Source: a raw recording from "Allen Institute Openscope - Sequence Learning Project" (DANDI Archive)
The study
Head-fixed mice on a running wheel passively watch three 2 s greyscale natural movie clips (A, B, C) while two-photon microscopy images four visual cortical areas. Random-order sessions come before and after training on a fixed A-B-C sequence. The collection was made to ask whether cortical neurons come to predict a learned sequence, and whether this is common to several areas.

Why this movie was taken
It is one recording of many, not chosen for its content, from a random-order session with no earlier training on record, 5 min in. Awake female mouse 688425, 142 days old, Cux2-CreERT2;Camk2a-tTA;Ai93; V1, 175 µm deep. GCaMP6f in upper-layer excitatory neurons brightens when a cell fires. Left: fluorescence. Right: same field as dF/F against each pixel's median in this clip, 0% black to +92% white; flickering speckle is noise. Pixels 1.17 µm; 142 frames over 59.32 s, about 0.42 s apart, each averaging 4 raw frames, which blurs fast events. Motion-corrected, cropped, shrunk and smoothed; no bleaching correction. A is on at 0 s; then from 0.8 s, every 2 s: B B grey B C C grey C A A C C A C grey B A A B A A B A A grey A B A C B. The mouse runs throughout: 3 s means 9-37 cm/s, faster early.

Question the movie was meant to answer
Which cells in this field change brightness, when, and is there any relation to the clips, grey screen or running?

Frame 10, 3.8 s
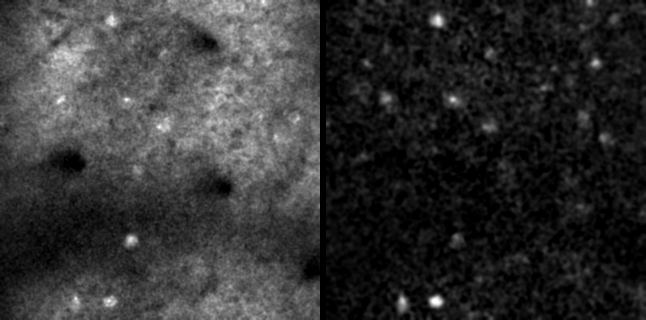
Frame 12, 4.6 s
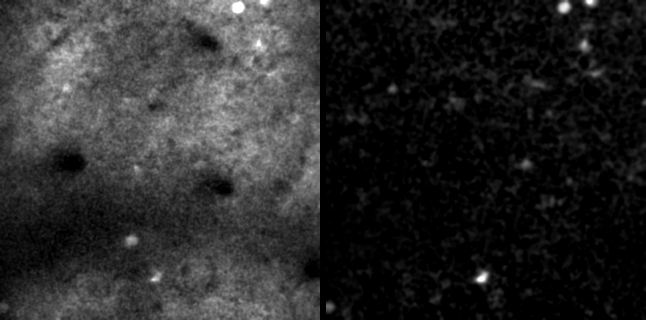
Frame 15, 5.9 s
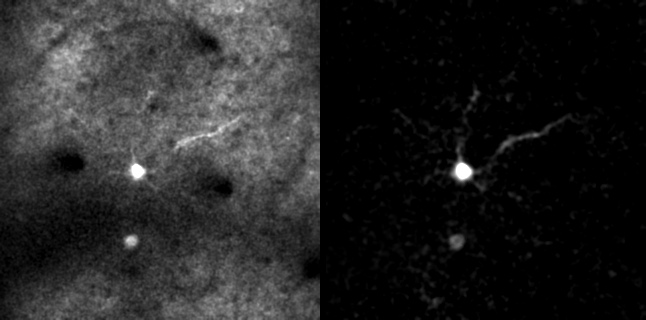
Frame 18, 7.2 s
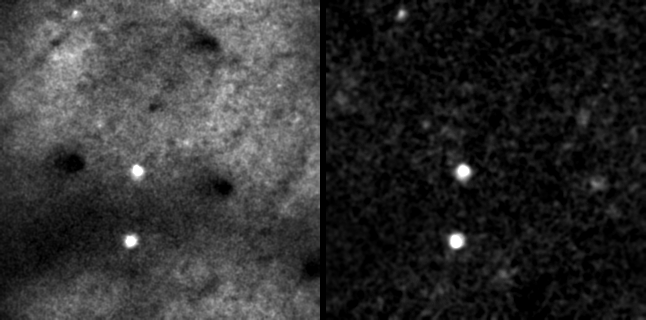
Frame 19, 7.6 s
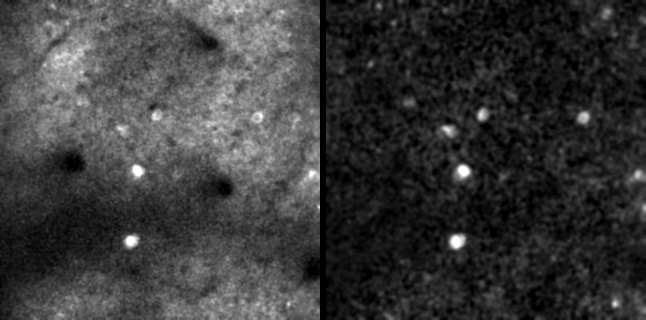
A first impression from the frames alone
B may recruit a different early group after grey than after another clip. Seen: both showings of B that follow grey (7.6 and 31.6-32.0 s) share an upper-middle cell and two right-edge cells, which are not clearly active in the sampled early-B frames after A or B (1.7, 3.4, 3.8, 43.8, 53.9 s). The reverse also holds. The lower-left pair fires at 1.7 s, across 3.4-3.8 s and at 43.8 s, with one member at 53.9 s, but is absent at 7.6 and 31.6 s. The upper-left cell, strong at 43.8 and 53.9 s, also seems faintly active at 1.7 s; all three of these showings follow A. The early-B ring cell fires in both contexts. Inference: what the summary read as members shifting within the minute may partly be dependence on the preceding screen, for example through adaptation to the previous clip or release from it by grey. Only two showings follow grey, and the cells were picked after looking.

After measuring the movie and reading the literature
Same clip, different neurons after a blank screen
In one minute from one mouse's visual cortex, 13 of 130 measured spots lit up for a film clip according to whether a blank screen (two showings) or another clip (five showings) came before, but no similar split was found in five other recordings, including the same field four days later.

First, what could not be tested: with two after-grey showings of B, no label test can go below p=0.048, the contrast was chosen after looking, and gaze and pupil are not available here. The cause is therefore inferred.

The observation holds. Clip B appears seven times in full, twice after grey. The upper-middle cell and one right-edge cell fire in both of those and in none of the other five; the upper-left cell fires only after clips; one lower-left cell is weaker after grey. Two of the reader's six cells are marginal. The showing at 36.8 s, which the reader did not list, fits. Among 130 automatically found ROIs, 13 split by context, six grey-only and seven clip-only, and no other choice of two showings gives more than six. The count falls to 10-11 when windows end before the next screen, and to 9-11 without borders, but stays the largest. Motion is at most 0.3 px. The 0.42 s bins happen to fall at a different phase in the grey showings; this can blur a response but should not remove one of 50% lasting two bins.

The split does not generalise on present evidence. 0 of 8 comparisons in five other movies show it, leave-one-out assignment there is 37 of 63, and power is limited by few repeat responders. One of those movies is the same field four days and an A-B-C training session later: two of the clip-linked cells now fire after grey as well, and the other named cells give no response to B or cannot be followed. Pooled pattern similarity looked significant until activity before clip onset was subtracted.

What does repeat is simpler. The field-wide transient is larger when a clip follows grey in 15 of 16 clip-by-movie strata, 12 of 13 without this movie. In the stationary mouse this depends on the measure.

My reading: grey releases adaptation and reshapes a sparse response to B (about 0.6 for this minute); an unrecorded state or chance remain open. The repeated effect is one of size, and agrees with mouse V1 work in which adaptation alters magnitude more than pattern. Dependence on the previous image is known in cat cortex, but within about 90 ms; here cells respond 0.7-1.2 s into the clip. Slow drift can imitate context. No paper from this dataset was found. Whether the loss at day 4 is training, drift or chance is untested. The full session, sorted by preceding screen with eye position and cells chosen on half the trials, would decide.

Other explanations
1) Unrecorded gaze, pupil or arousal state shared by the two grey showings (about 0.22). For: n=2, no eye data here, trial variability is high (lower-left 1 skips one of three after-A showings on day 4). Against: those two are 24 s apart and run at 28 and 9 cm/s, yet resemble each other (0.54) more than showings 4-6 s away (0.13, -0.02). Untestable here.
2) Chance plus selection after looking (about 0.15). For: label p cannot go below 0.048; the cell count finds no like split elsewhere. Against: 13 versus next best 6; the unlisted 36.8 s showing fits.
3) Carry-over calcium. Against here: named cells rise from baseline within B and the main-B split survives pre-onset subtraction. It did inflate the pooled similarity test (0.052, p 0.016-0.020, to 0.018, p 0.25), so that is not used.
4) Averaging and excerpting. The 4-frame bins start at nearly the same phase in both grey showings (-0.07, -0.09 s) and later in the others (0.04 to 0.22 s), and late bins in the others run into the next screen. A strict window lowers the count from 13 to 10-11 but keeps it top. Contiguous averaging blurs but should not delete a 50% response lasting two bins. The dF/F panel was not used for amplitudes.
5) Focus shift with grey. The slight drop in resemblance may be activity or a sub-cell z movement; not separable. Single-cell gains and losses up to 70% argue against it.
6) Generic grey-offset cells: silent for C and A after grey, one showing each.
7) Drift or running: contexts interleave, speeds overlap; drift still adds to upper-left and ring cell.

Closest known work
Nearest: PMC2860500 (opened), cat areas 17/18, patterns in direct succession or after 250 ms grey; early activity reflects the difference from the previous image, later the current one. Same: response pattern depends on grey versus image before. Differs: multi-unit, flashed patterns, within about 90 ms; here imaged mouse cells, 0.7-1.2 s into a movie clip. Left as new: only that longer-delay, single-cell movie case, seen in one minute.
PMC2785877 (opened): cat V1 ensembles carry the preceding stimulus for several hundred ms, partly by adaptation. Same kind, letters.
PMC10724159 (opened): mouse V1, adaptation changes response magnitude, direction largely invariant. Fits the larger transient, speaks against a change of pattern, but tests minutes-long environments.
PMC10849505 (opened): mouse V1 L2/3 sequences; the same element is decodable by context, and also by block even after identical grey, so slow drift can mimic context.
PMC8397750 (opened): mouse V1 movie episodes precise in time, unstable in gain over weeks; every repeat follows grey, so no context test.
PMC13648692 (opened): mouse V1 oddball gratings, adaptation and expectation in separate population dimensions.
PMC3789212, PMC5298877 (not opened, abstracts): contrast adaptation in mouse V1.

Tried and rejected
Pooled pattern similarity over movies: significant raw, gone after pre-onset subtraction; rejected as support.
Context selectivity as a fixed property: rec_16015314 is the same field four days later (affine r=0.80, block residuals at most 1 px). There lower-left 1 fires after grey (119, 38%) as after clips (110, 136, 8, 60%), upper-left reaches 10 and 26% after grey; lower-left 2, ring and upper-middle do not respond to B; right-edge 1 is at baseline for B at the border; right-edge 2 is outside. Clip-only cell (269,62) fires to every day-4 B. One grey-only cell (295,187) fires there late in one of two after-grey showings (z 19) and once after A (z 7): not counted.
Results in other movies that favour the idea but were not used, being isolated among eight: other5 A leave-one-out 8/9 (p 0.03; cell count 0), other3 A graded count 2 cells (p 0.01; leave-one-out 3/9).
Correction: an earlier draft said the field transient is absent in the stationary mouse. There it is -0.6% relative to pre-onset level but +1.2% in absolute level (p 0.001), so it depends on the measure. Per movie, other6 (p 0.06, 0.08) and other4 absolute (p 0.07) are not significant alone.
A check stopped on the out-of-field cell; the rest was rerun in a check.

